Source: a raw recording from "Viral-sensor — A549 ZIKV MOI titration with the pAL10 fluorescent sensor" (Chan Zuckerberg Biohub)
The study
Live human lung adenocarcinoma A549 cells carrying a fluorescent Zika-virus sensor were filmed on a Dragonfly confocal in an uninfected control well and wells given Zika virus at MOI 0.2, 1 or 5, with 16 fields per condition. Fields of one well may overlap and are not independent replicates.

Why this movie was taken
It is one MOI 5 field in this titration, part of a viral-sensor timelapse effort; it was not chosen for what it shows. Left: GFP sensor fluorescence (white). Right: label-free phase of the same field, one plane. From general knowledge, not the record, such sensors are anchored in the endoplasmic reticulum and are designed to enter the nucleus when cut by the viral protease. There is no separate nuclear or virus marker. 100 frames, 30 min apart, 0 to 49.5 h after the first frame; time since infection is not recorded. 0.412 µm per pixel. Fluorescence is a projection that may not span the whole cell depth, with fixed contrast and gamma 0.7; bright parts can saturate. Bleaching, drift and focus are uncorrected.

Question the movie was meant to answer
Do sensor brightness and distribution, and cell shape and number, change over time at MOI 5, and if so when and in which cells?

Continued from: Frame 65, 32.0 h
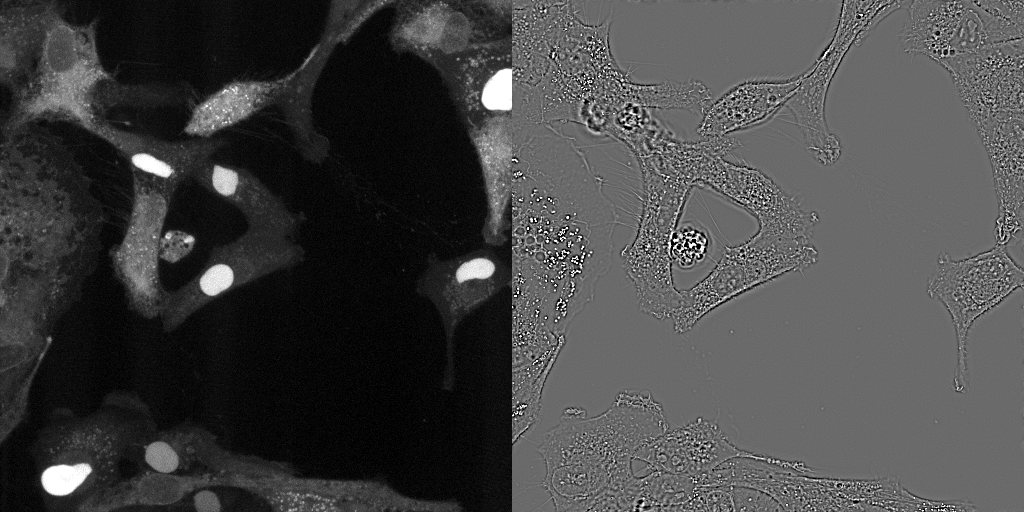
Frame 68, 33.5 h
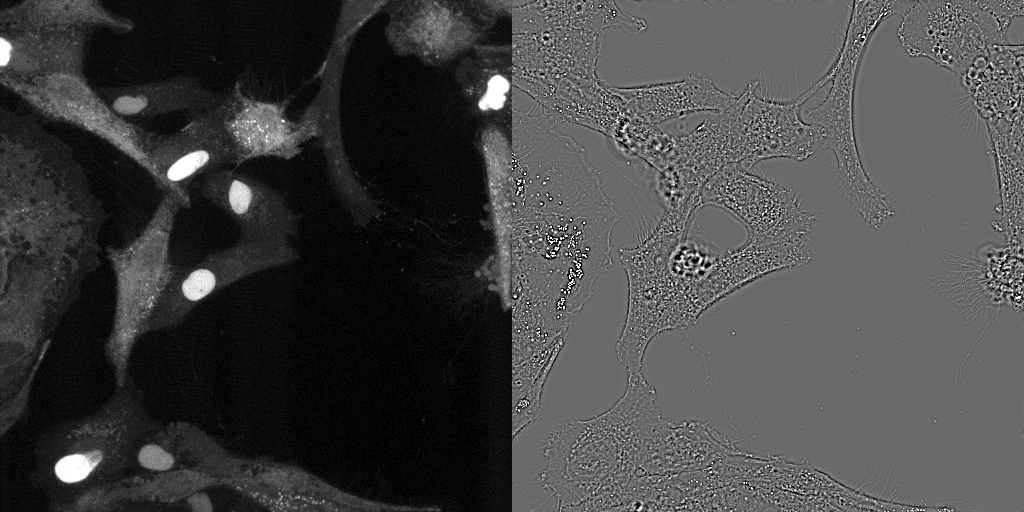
Death has resumed among switched cells at the far edge. The cell that pushed out and withdrew a long process keeps its filled nucleus through 32.5 h. By 33.0 h it has torn off its adhesions and contracted to a bubbly mass ringed by retraction fibres at the field edge, its filled nucleus no longer in view, at least 6.5 h after that nucleus first appeared. Dim blebs of GFP beside a bright neighbour at 33.5 h mean that its membranes have not all failed. A second switched cell there may be following: by 33.5 h its nucleus is lobed and round bubbles swell around it, although earlier lobing elsewhere was reversible.

The dead sister's remnant keeps GFP to 33.0 h, then loses it by 33.5 h as its outline flattens, which suggests late rupture of a still-sealed body.

The newcomer extends a process to meet a lower-border cell, and the crawler pulls onto the cluster behind ruffles; neither nucleus clearly fills. A nucleus brighter than its dim cytoplasm appears from 32.5 h as a bright upper-left cell draws aside, so it was probably uncovered rather than newly switched.

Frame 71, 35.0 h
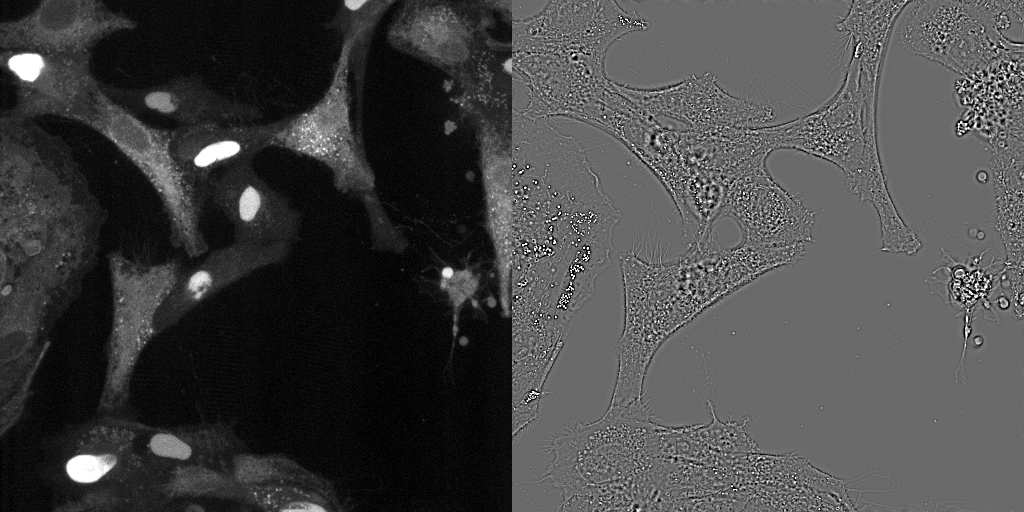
Switched cells at the far edge continue to die, and a third switched cell may be in trouble beside the cluster. The second far-edge cell, its nucleus lobed at 33.5 h, has no bright nucleus by 34.0 h, only dim scattered pieces and a large bubbly mass, so its lobing came just before membrane failure. The body ringed by retraction fibres nearby, which still holds GFP, draws into a blebbed cluster with detached fragments; a bright sphere stands out by 35.0 h, consistent with apoptotic packaging.

The granular neighbour's nucleus is smooth until 34.0 h, then shrinks and gains dark hollows by 35.0 h, as the vacuolated debris flattens over it. Vacuoles pressing into the nucleus, perhaps engulfed debris, could explain this; so could early nuclear breakdown, but the cell stays spread.

The newcomer withdraws its upper tip from the bright upper-left cell, leaving fibres. The crawler turns back onto the dim far-edge cell, with many puncta around a clearly unfilled nucleus, so neither shows sensor cutting.

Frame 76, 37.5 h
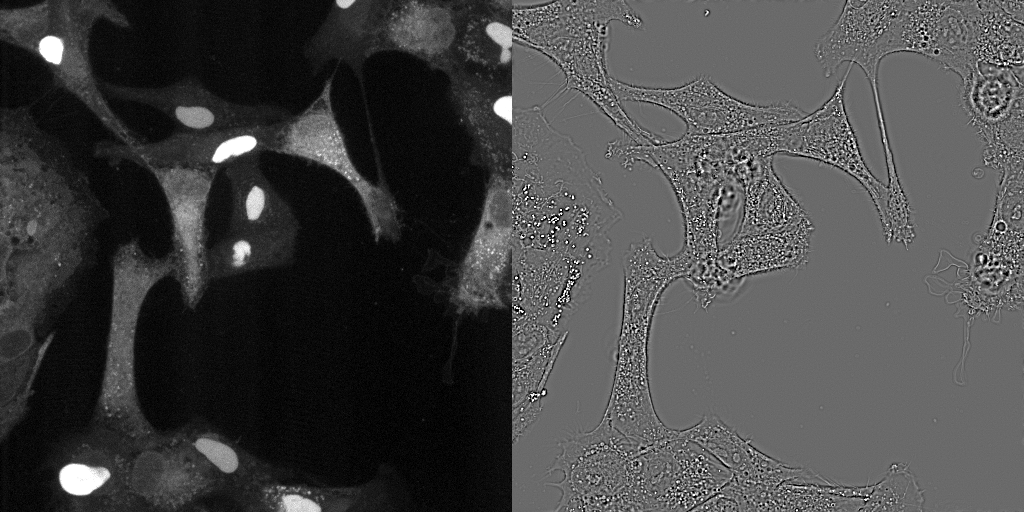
The granular neighbour is still alive, because its nucleus recovers repeatedly beneath the shifting vacuoles. The hollows fill by 35.5 h, a crease crosses it at 36.0 h, only a small bright piece remains at 37.0 h, and a larger notched body returns by 37.5 h. Ruptured membranes would not regain GFP this way, so vacuoles probably deform the nucleus or lift it partly out of the imaged depth; my suggestion of early nuclear breakdown now looks less likely.

At the far edge, the fibre-ringed dying body loses its GFP by about 36.5 h, bright sphere included. A bright neighbour then spreads a frilled margin over its bubbly remains, and the other large bubbly mass rounds into a smooth-edged body against living cells. Both suggest debris clearance, perhaps engulfment, though internalisation is not shown.

The bright upper-left cell moves its body and nucleus down into the cluster, until only a tapering process links it to the upper-left switched cell. The newcomer stands apart as a tall, anchored column rising from the lower border, and the crawler shortens. None of these three nuclei clearly outshines its cytoplasm.

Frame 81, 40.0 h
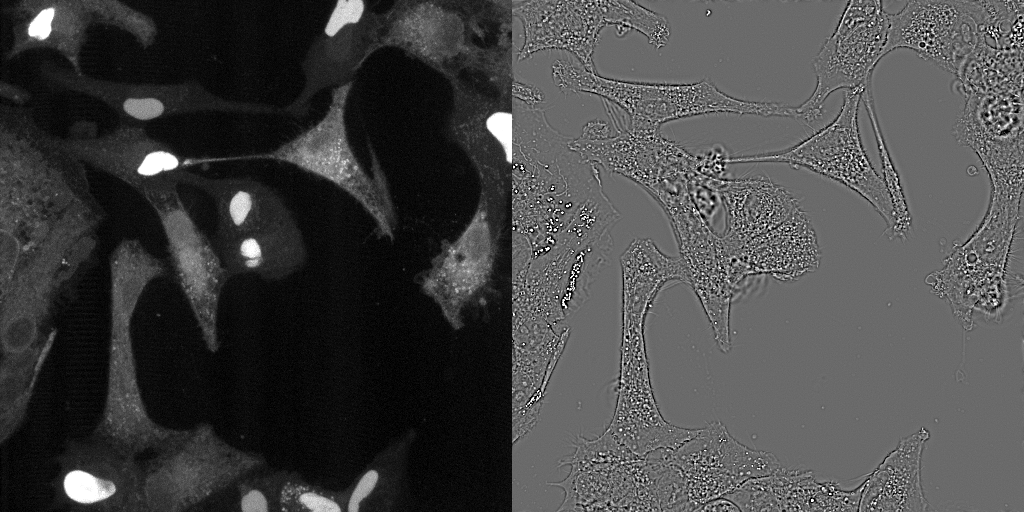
The survivors are redistributing their contacts, with no new death visible. The unswitched crawler narrows its hold on the cluster: its broad attachment beside the brightest nucleus tapers from 38.5 h into a taut strand by 40.0 h, probably because actomyosin tension thins it while an adhesion there holds. The upper-left switched cell withdraws its long process too, while the dim-bodied switched cell below it sends one across to the far-edge cells. Filled nuclei therefore still do not prevent coordinated motility.

The granular neighbour's nucleus dims to two small pieces at 38.5 h, then regains a bright, creased body by 40.0 h, again favouring reversible deformation under vacuoles. The smooth nucleus beside it, inside the same broadening, fan-shaped outline, belongs to the upper switched cell, so these are two cells pressed together.

The far-edge bright cell spreads further over the bubbly remnant, strengthening the case for engulfment without proving it. In the bright cell that came from the upper left, the nucleus now matches its cytoplasm but does not clearly outshine it, so switching remains unproved. The newcomer's nucleus stays hard to tell from its cytoplasm.

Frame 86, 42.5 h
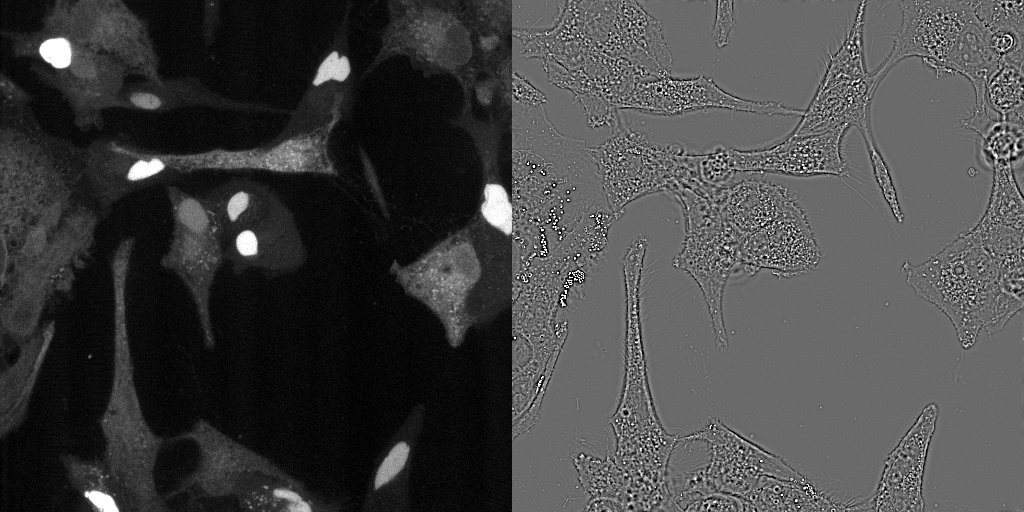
The bright cell that came in from the upper left has probably now switched, so viral protease appears to be active in a cell that stayed unswitched for most of the movie. Its nucleus stands out above the cytoplasm from about 41.0 h and is distinctly filled by 42.5 h, its signal up by about half since 39 h while the cytoplasm dims. The cell stays spread and tapered, so rounding does not explain it. This comes about 30 h after the first switches. Virus released by neighbours could have infected it, but slow progress of an early infection is also possible. The newcomer, still a column at the lower border, shows no such filling.

The crawler also stays unswitched. Its taut strand thickens from 41.0 h into a broad process along the cluster, so the strand had kept its adhesion and now carries advancing cytoplasm. Its opposite tail releases between 41.5 and 42.0 h, leaving retraction fibres as the body is drawn in.

At the lower border, a switched cell's nucleus becomes a crescent, then a dim band by 41.5 h. Bright pieces reappear at 42.0 h over a bubbly region, so deformation or early death both remain possible as it leaves the field.

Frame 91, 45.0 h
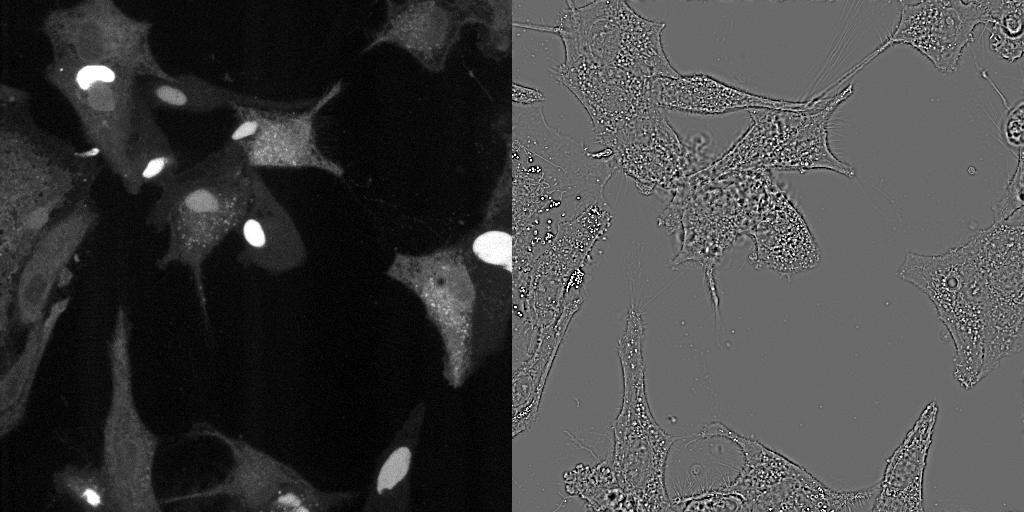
Death returns to the cluster, in one of the two switched cells that share the fan-shaped outline. The upper cell's pear-shaped nucleus is still bright at 43.5 h, but by 44.0 h only dim pieces remain over a coarse, bubbly region, so its nuclear and plasma membranes have probably failed, about 31 h after its switch. The granular neighbour beside it survives, its nucleus smooth and bright inside intact, dim cytoplasm although it switched at about the same time. Time since switching therefore does not set the moment of death on its own.

A lower-border switched cell may be in trouble: by 45.0 h its nuclear GFP has shrunk to a small spot and its margin is knobbly, though similar changes reversed in other cells.

The late switcher's nucleus stays filled, strengthening the case for sensor cutting there. The crawler breaks its process along the cluster by 44.0 h, leaving a bright fragment stuck beside the large border cell, and contracts into a compact, anchored body, still without clear nuclear filling. The notched switched cell is drawn in beside it, leaving retraction fibres.

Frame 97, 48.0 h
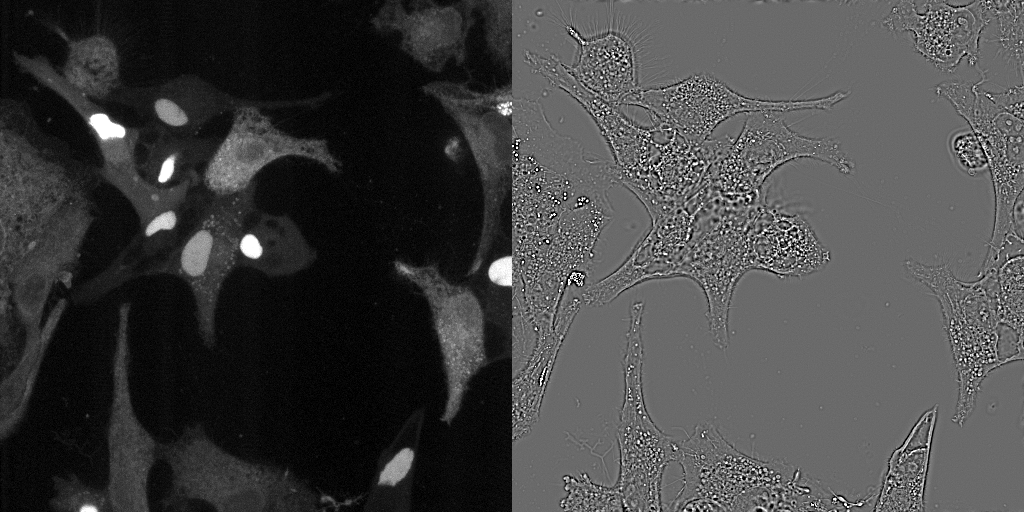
The survivors are still rearranging, while another switched cell at the lower border probably dies. It keeps two bright, rounded nuclear pieces until 46.5 h, but by 47.0 h only dim beads remain over a bubbly area, in keeping with membrane failure. The other lower-border cell instead respreads by 45.5 h with a larger bright nucleus, so its shrinkage was reversible.

The switched cell beside the crawler sends a process across the gap from 46.0 h, and its nucleus, briefly notched, follows and smooths. Filled nuclei therefore still allow nuclear translocation and traction. The late switcher, tapered and full of puncta, shows a larger, brighter nucleus, which supports continued sensor cutting.

The crawler pulls onto the cluster, its rimmed nucleus still dimmer than its cytoplasm. The unswitched upper-left cell, spread with a dim nucleus at 47.5 h, is round by 48.0 h amid retraction fibres, its dim nucleus replaced by an irregular GFP-poor centre. That fits entry into mitosis, with ER excluded from around the chromosomes, better than simple retraction.

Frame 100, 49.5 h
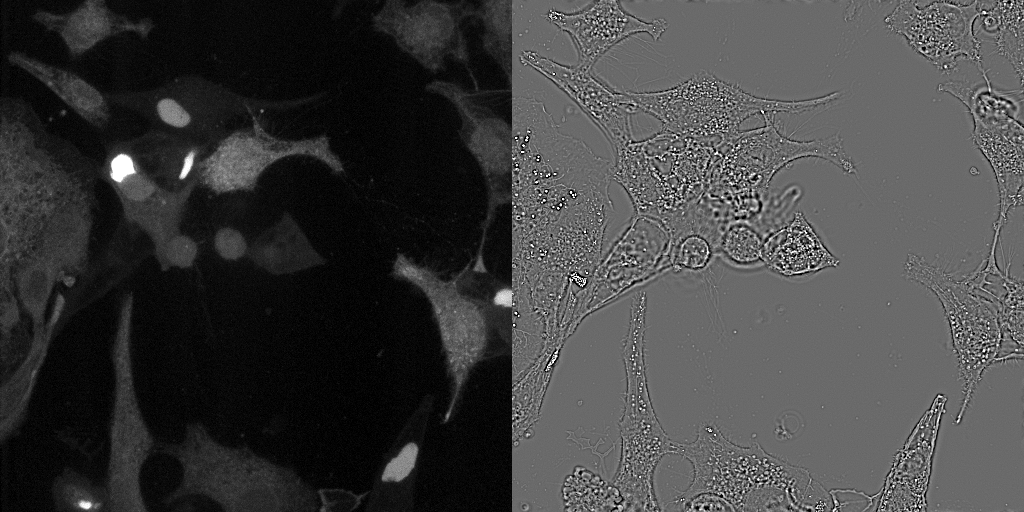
The late switcher, whose nucleus had filled with cleaved GFP, divides, so late sensor cutting did not stop its cell cycle. By 48.5 h its filled nucleus is gone and GFP is even throughout the still-spread cell, as nuclear envelope breakdown would allow. It rounds into a smooth oval by 49.0 h, leaving retraction fibres, then becomes two smaller spheres by 49.5 h, without blebs or clear GFP loss. This repeats the earlier division of a switched cell at the lower border.

Its switched neighbours die instead. The nuclei on either side shrink by 48.5 h and lose their bright GFP by 49.0 h. One, the granular neighbour, about 36 h after its switch, is left as a coarse body with dim, even GFP, so its nuclear envelope has failed before all its GFP escaped; the other leaves a swollen area with almost none. A lower-border nucleus also shrinks inside a bubbly body by 49.5 h and may follow.

The rounded upper-left cell has divided: two cells lie in its place by 48.5 h and respread by 49.0 h, still joined and without filled nuclei. The crawler ends without clear switching, so responses remain cell-specific.

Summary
Zika protease made in infected A549 cells should cut the ER-tethered sensor and release GFP into the nucleus. At 0 h sensor fills the cytoplasm around dimmer nuclei, and at 3.5 to 4 h a bright cell divides. A long lower-border cell fills its nucleus by 10 h; the two sisters and the upper cell follow by 12 to 13 h, and their neighbour clearly by 14 h. Most switched cells keep crawling, and several nuclei notch and recover. Death among switched cells starts at about 21 h with detachment, blebbing, loss of nuclear GFP or bubbly remnants. One sister dies then, the other by 27.5 h, far-edge cells at 33 to 34 h, the upper cell at 44 h and the sisters' neighbour at about 49 h. A switched lower-border cell instead divides at 26.5 to 28 h, and its daughters' nuclei refill. The crawler and the newcomer never clearly switch, whereas a bright cell from the upper left does at about 41 h and divides at 49 to 49.5 h.

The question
Largely answered for distribution. Nuclei are dim at 0 h but filled by 13 to 14 h in the early cells, reaching nearly twice the cytoplasm in the sisters by 13 h, and filled in most of the cluster at 20.5 h. The upper-left cell follows near 41 h; the crawler, newcomer and large vacuolated cell do not clearly switch. A comparison supports infection as the cause: two uninfected fields show essentially no filled nuclei over the same 49.5 h, a second MOI 5 field shows many by 16.5 h, and an MOI 1 field shows none at 21.5 h and a few from 26.5 h. That fits a dose effect, but with one or two fields per condition it is not a measured one. Shape changes are mostly motility and division until blebbing and collapse from 21 h. Cell number was not counted: division and immigration offset death, and cells cross the field edge. Whole-field sensor brightness roughly doubles by 32 h and falls by 49.5 h, but the area covered by cells triples over the rise and a control field brightens as it fills, so this is not a per-cell trend. Saturation and focus also limit it.

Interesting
First, the delay from switch to death varies widely: about 9 h in one sister, 14.5 h in the other, 31 h in the upper cell and 36 h in the sisters' neighbour. This could reflect different viral load or apoptotic threshold. I am confident in the sisters and fairly confident in the other two, which pass through crowding. Test it by tracking many cells with a nuclear marker, caspase and membrane-integrity dyes, then staining viral RNA.

Second, switched nuclei lobe and notch, then often recover, as at 29 and 32 h. Cytoskeletal force or overlying debris and vacuoles, as at 26 and 37.5 h, could cause this. Reversibility is fairly sure, the cause is not. Image lamin, actin and microtubules in 3D in infected and control cells, with myosin inhibition.

Third, cells with filled nuclei divide, at 26.5 to 28 h and again at 49 to 49.5 h, and the first pair's nuclei refill, so sensor cutting does not by itself block mitosis. I am fairly sure of both, less so of the first pair's second daughter at the field edge. A histone marker and longer filming would show how often this happens and whether daughters outlive undivided switched cells.

